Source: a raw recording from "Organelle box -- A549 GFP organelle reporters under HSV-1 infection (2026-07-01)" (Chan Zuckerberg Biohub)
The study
Live A549 human lung adenocarcinoma cells, each well carrying one GFP-tagged organelle marker, were left uninfected or infected with mCherry-tagged herpes simplex virus 1 (HSV-1) at MOI 3 and imaged on a spinning-disk confocal every 3 h.

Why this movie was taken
It is one of 9 uninfected control fields for this marker, for comparison with 16 infected fields from well B6; nobody chose it for what it shows. No virus was added to this well. Top left: GFP-tagged CLTA, a marker for clathrin-coated vesicles (maximum projection, which may not span the whole cell depth). Top right: label-free phase reconstructed from brightfield, one plane. Bottom left: the virus's mCherry channel, one plane. Bottom right: Hoechst (DNA), one plane. There are 7 frames, at 0, 3, 6, 9, 12, 15 and 18 h after virus was added to the infected wells; 0.351 µm per pixel. Cells can move, divide or detach unseen between frames. Fluorescence is shown at fixed contrast with gamma 0.7, and the brightest parts can saturate. Bleaching, drift and focus are uncorrected. Fields of one well may overlap and are not independent replicates.

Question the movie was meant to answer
Without virus, do the CLTA-GFP distribution, cell shape and number, nuclei or mCherry-channel signal change over 18 h, and if so, how?

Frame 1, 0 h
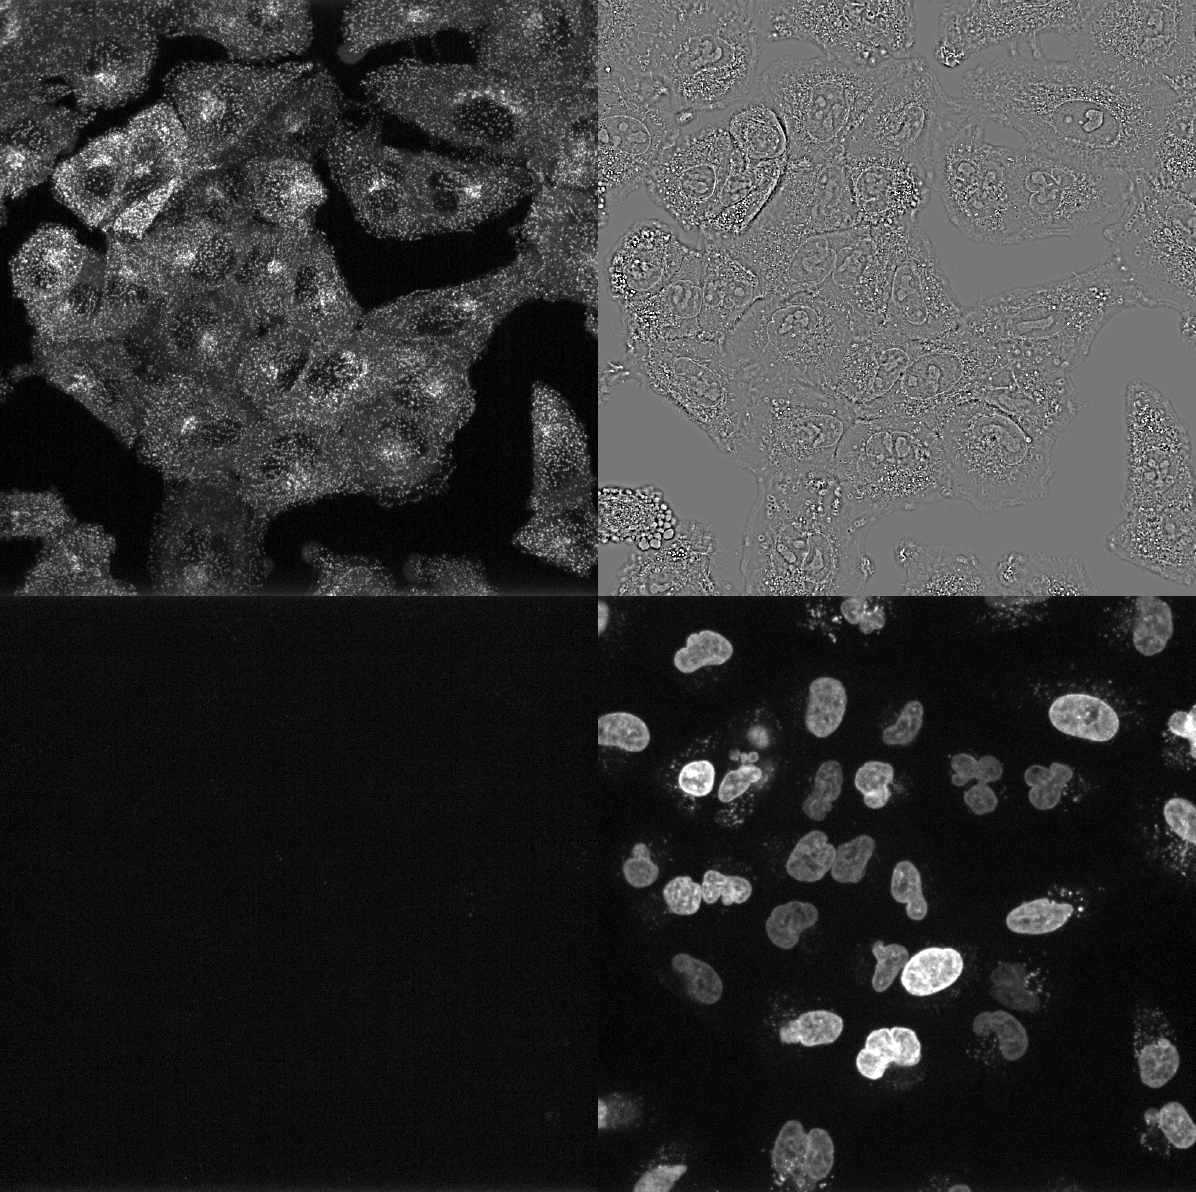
These A549 lung carcinoma cells form a spread epithelial island with open substrate around it. Their CLTA-GFP is a clathrin light chain. In cells generally, clathrin triskelia assemble into coats that bud vesicles from the plasma membrane during endocytosis, and from the trans-Golgi network and endosomes to sort cargo such as lysosomal enzymes. Here both pools seem present: fine puncta are scattered out to the cell margins, and a denser cluster sits beside many nuclei, probably trans-Golgi and recycling endosomes. A maximum projection cannot separate surface pits from internal vesicles. A few compact cells carry more signal, through higher expression or greater thickness.

With no virus added, the experiment asks how far this organization drifts through growth, crowding and repeated imaging alone. The mCherry channel is essentially empty, setting the background.

The population is adherent but not uniform. Many nuclei are lobed or kidney-shaped, and one cell near the brightest CLTA cells has small DNA bodies resembling micronuclei, so abnormal nuclear shape here precedes and does not require infection; past mitotic errors are a likely cause. Cytoplasmic Hoechst specks are probably dye held in lysosomes. No clear mitotic figure is visible, and one cell at the lower left edge is covered in round blebs or vesicles, perhaps stressed or dying.

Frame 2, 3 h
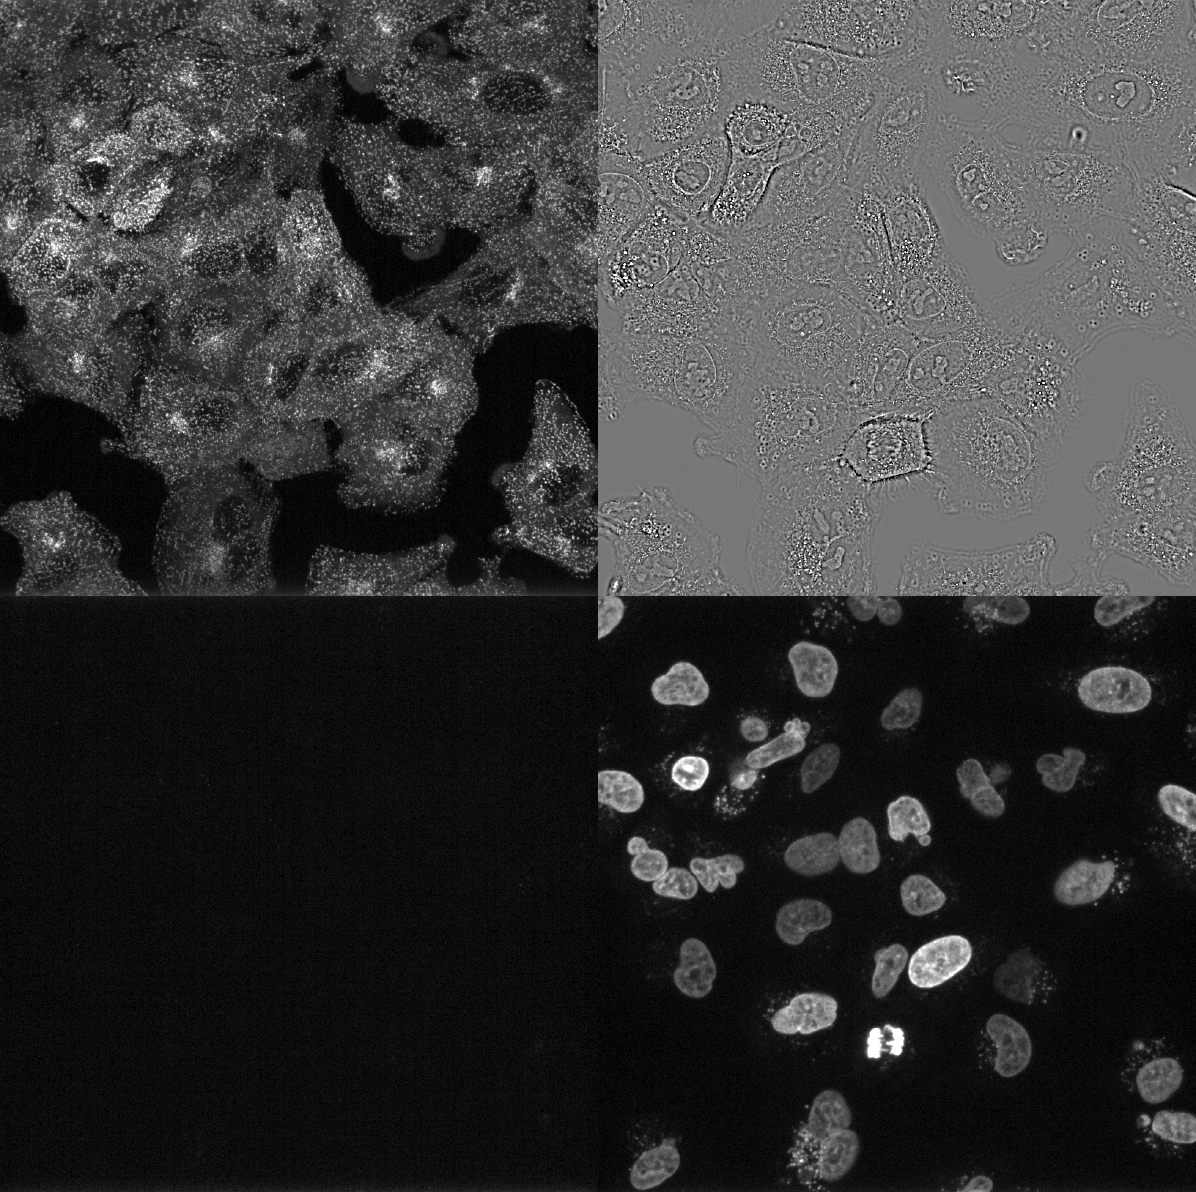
One cell at the island's lower edge has entered anaphase: its chromosomes form two parallel, very bright masses only about 8 µm apart, with strands of DNA still spanning the gap. This early in anaphase the strands could be trailing chromosome arms, or bridges and lagging chromosomes; only the latter would be an error, of the kind that can produce the micronuclei and misshapen nuclei already common here. It appears to be the cell whose bright, three-lobed nucleus lay here at 0 h, so a lobed nucleus did not block mitotic entry. Its body has contracted but remains tethered by short retraction fibres, and its CLTA-GFP has become a faint haze without a juxtanuclear cluster. That fits the Golgi dispersal known in mitosis, though height and focus may contribute.

Neighbouring cells kept their puncta and clusters while spreading and migrating, closing much of the open substrate at the upper left. Several interphase nuclei changed outline, so lobing is partly dynamic or orientation-dependent. The blebbed cell at the lower left is no longer recognizable; its fate is unknown. The mCherry channel remains at background.

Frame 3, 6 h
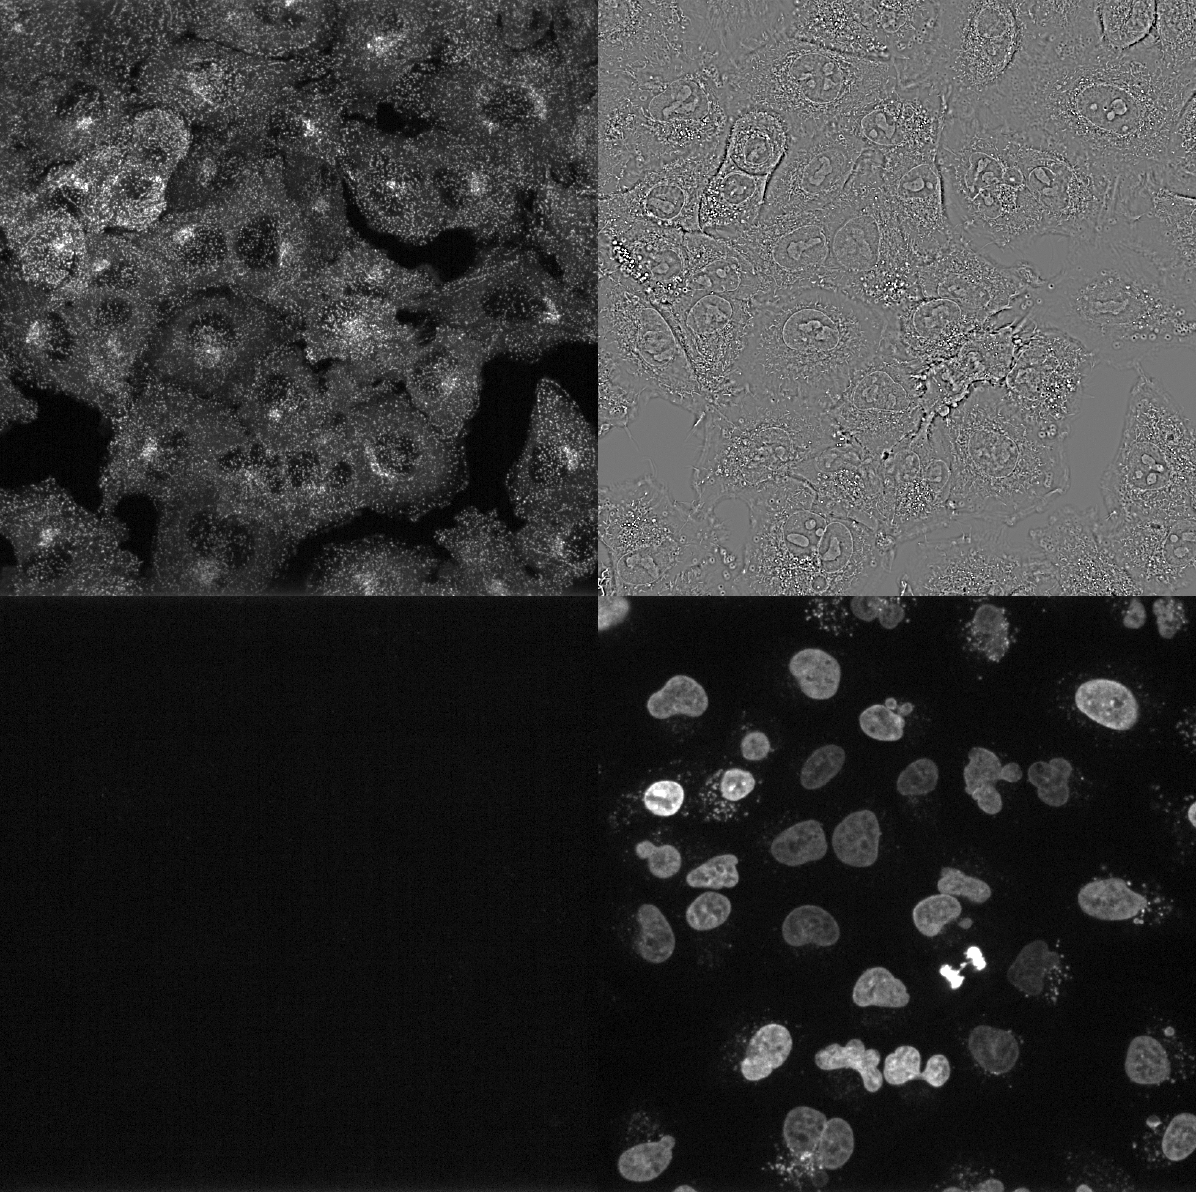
The cell that was in anaphase at 3 h has probably completed division, and a nearby cell has taken its place in mitosis. Two adjacent nuclei now occupy the site, one knobbly and multilobed, the other two lobes joined by a narrow neck. CLTA-GFP puncta surround these lobes, so interphase trafficking is probably resuming. If they are the daughters, nuclear envelopes re-formed around unevenly gathered chromosomes, which supports faulty segregation as a source of the abnormal nuclei.

The new mitotic cell, probably the one with the large, bright oval nucleus earlier, is in late anaphase or telophase. DNA still stretches between its separating chromosome masses, a second likely bridge, so such errors recur without virus. Its contracted body keeps irregular attachments to the substrate.

Elsewhere, interphase cells spread and moved into the gaps, narrowing the clefts, while keeping scattered CLTA-GFP puncta and juxtanuclear clusters. mCherry stays at background.

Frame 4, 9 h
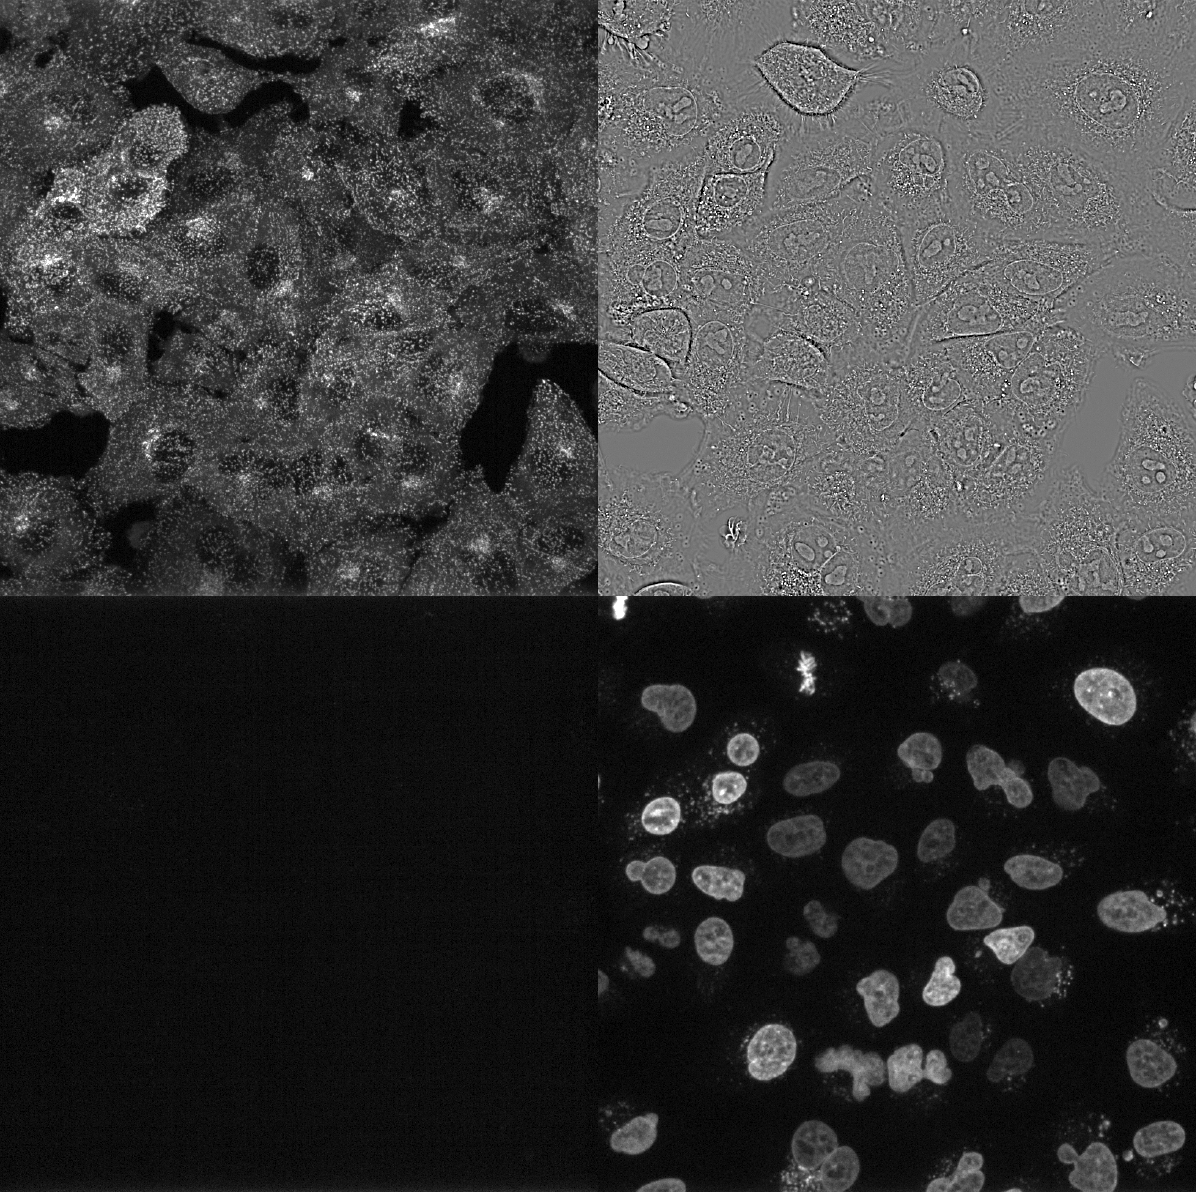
The island is proliferating: several divisions finished between frames, and new ones are under way. Three single nuclei on the left and lower right have each been replaced by a smaller, dimmer pair, most simply daughter nuclei from unseen mitoses. The telophase cell of 6 h has become two separated, bright, angular nuclei with no bridge still visible, so that DNA link probably resolved or broke. In contrast, the knobbly and two-lobed nuclei beneath keep their shapes, suggesting that this malformation outlasts mitotic exit.

Near the top, a cell that had a rounded interphase nucleus is now in metaphase, its plate seen edge-on. It has pulled in its margins, leaving retraction fibres and fresh gaps; its CLTA-GFP puncta persist without the earlier juxtanuclear cluster, consistent with Golgi dispersal. Condensed DNA at the upper-left edge probably marks another mitosis.

Elsewhere, spreading cells closed the upper-right cleft and kept their CLTA pattern. mCherry remains at background.

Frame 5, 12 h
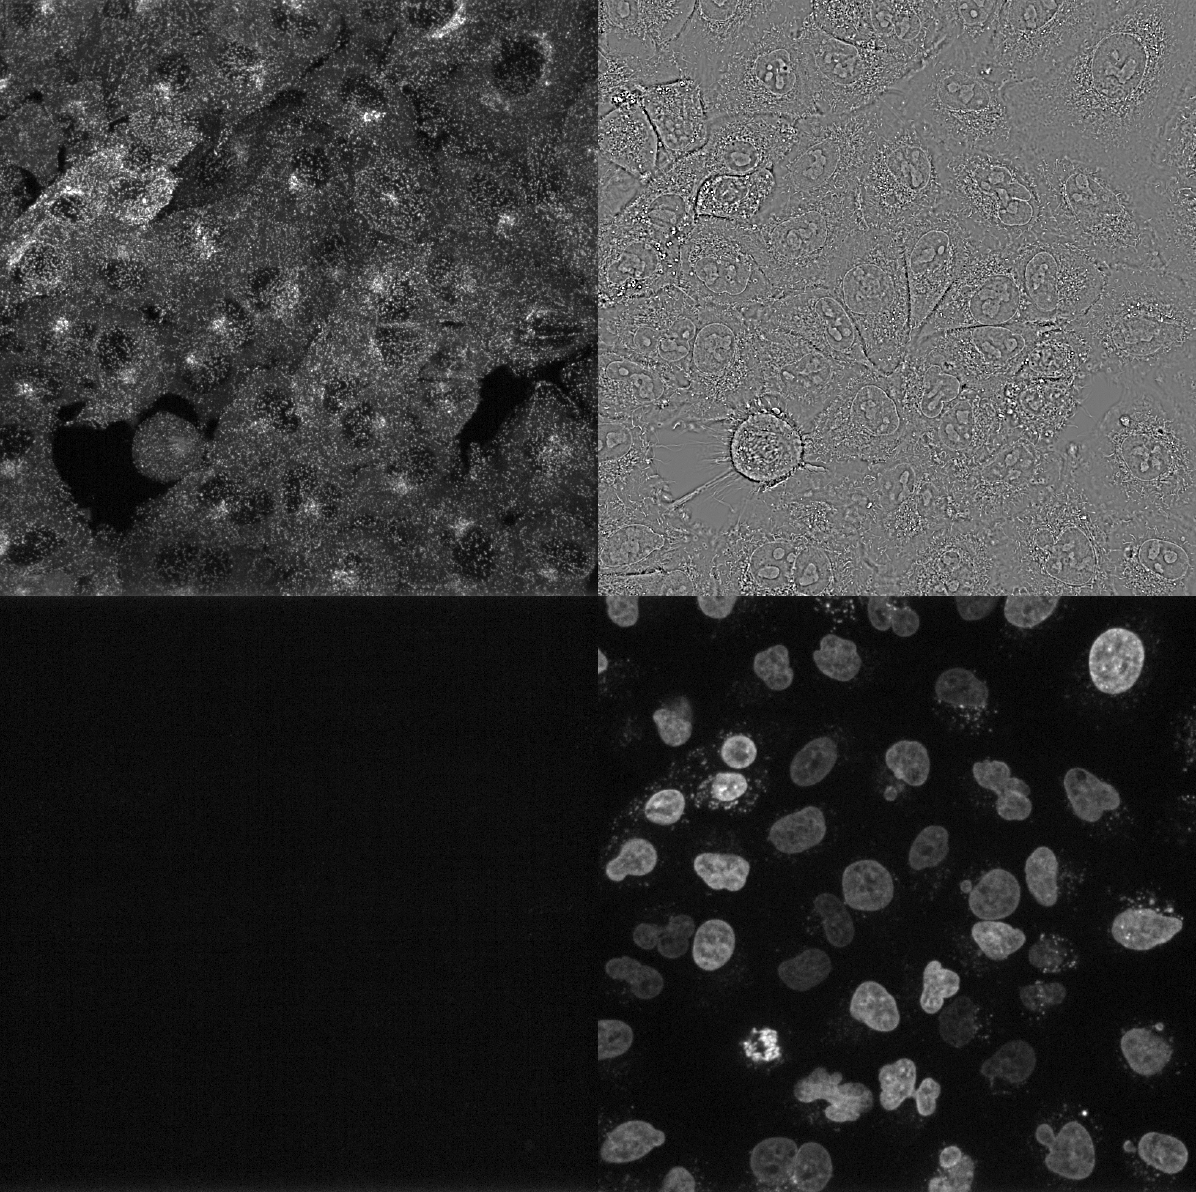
The monolayer keeps cycling: the top cell in metaphase at 9 h has finished dividing, leaving two interphase-like nuclei. Its daughters have respread and largely closed the gaps around them, and bright CLTA-GFP clusters lie beside the nuclei again, as expected when the Golgi reassembles after mitosis. A dim nucleus at right has become two smaller ones, probably another unseen division. The newborn pairs at left and centre have enlarged, and the central pair has smoothed, consistent with post-mitotic nuclear growth.

The cell with the large bright nucleus beside the left gap has entered mitosis. Its chromosomes form a ring, probably prometaphase or a metaphase plate seen end-on. Its body has rounded, exposing substrate while retraction fibres hold it in place. Its CLTA-GFP is mostly a haze, but one smooth patch, about twice as bright as the rest of the cell, overlaps one side of the ring. This is probably clathrin on a tilted spindle: CLTA-GFP gathers at the mitotic spindle in U2OS cells (PMC2994903), where clathrin stabilizes kinetochore fibres. A remnant of the Golgi cluster cannot be excluded without a microtubule marker.

The knobbly and two-lobed nuclei persist, and two nuclei have small DNA bodies nearby, possibly micronuclei or buds connected out of plane. mCherry stays at background.

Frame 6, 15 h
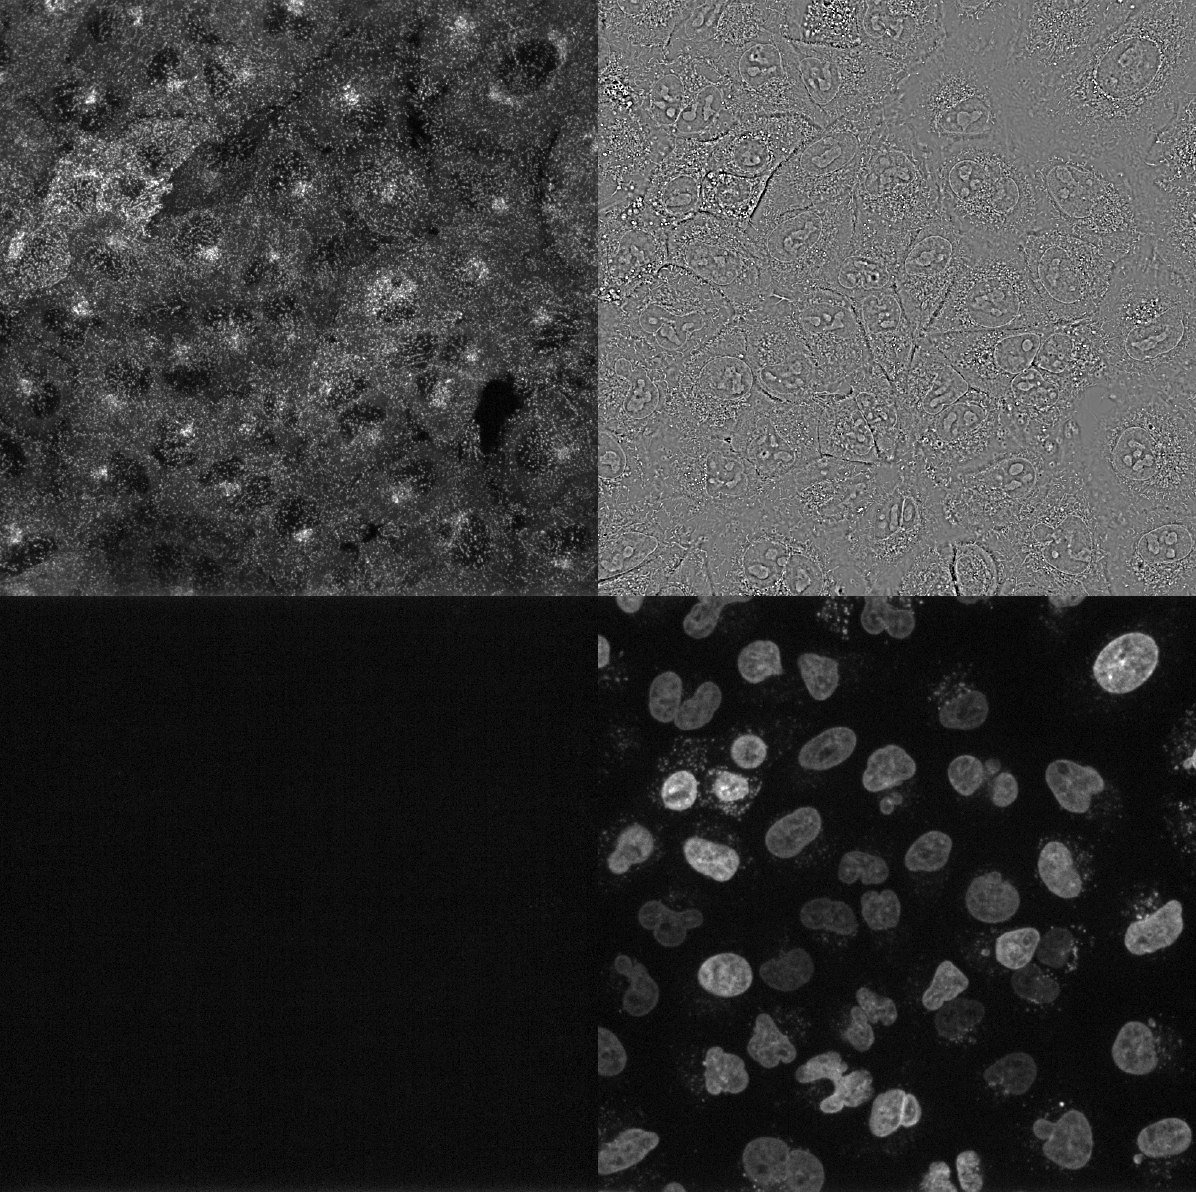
The cell rounded in mitosis at 12 h has divided. Two lobed, decondensed nuclei lie where its chromosome ring was, and the daughters have respread, closing the left gap within 3 h. Compact CLTA-GFP clusters now lie near both nuclei, consistent with the Golgi and endosomes regathering. A large round central nucleus has been replaced by two smaller, dimmer ones. A nucleus just below has likewise become a small lobed pair in compact, sharply bordered cells, and a misshapen nucleus at the bottom edge has given way to two in cells with a fresh border between them, probably from other unseen divisions. At the upper left, two nuclei now lie where one partly out-of-plane body was; they share a single CLTA cluster with no border visible between them, so this may be a binucleate cell from incomplete cytokinesis. No mitotic figure is visible now.

Some nuclei changed shape without evident division. A multilobed nucleus at upper right now appears as two rounded bodies and a smaller one, perhaps fragments or lobes joined out of plane. The knobbly nucleus has bent into a C and its two-lobed neighbour has folded together, so malformation persists while its shape remains mobile. Small DNA bodies persist beside one upper nucleus.

Crowding has shrunk the right gap, leaving under 1% of the field bare, while scattered CLTA puncta and juxtanuclear clusters persist. mCherry stays at background.

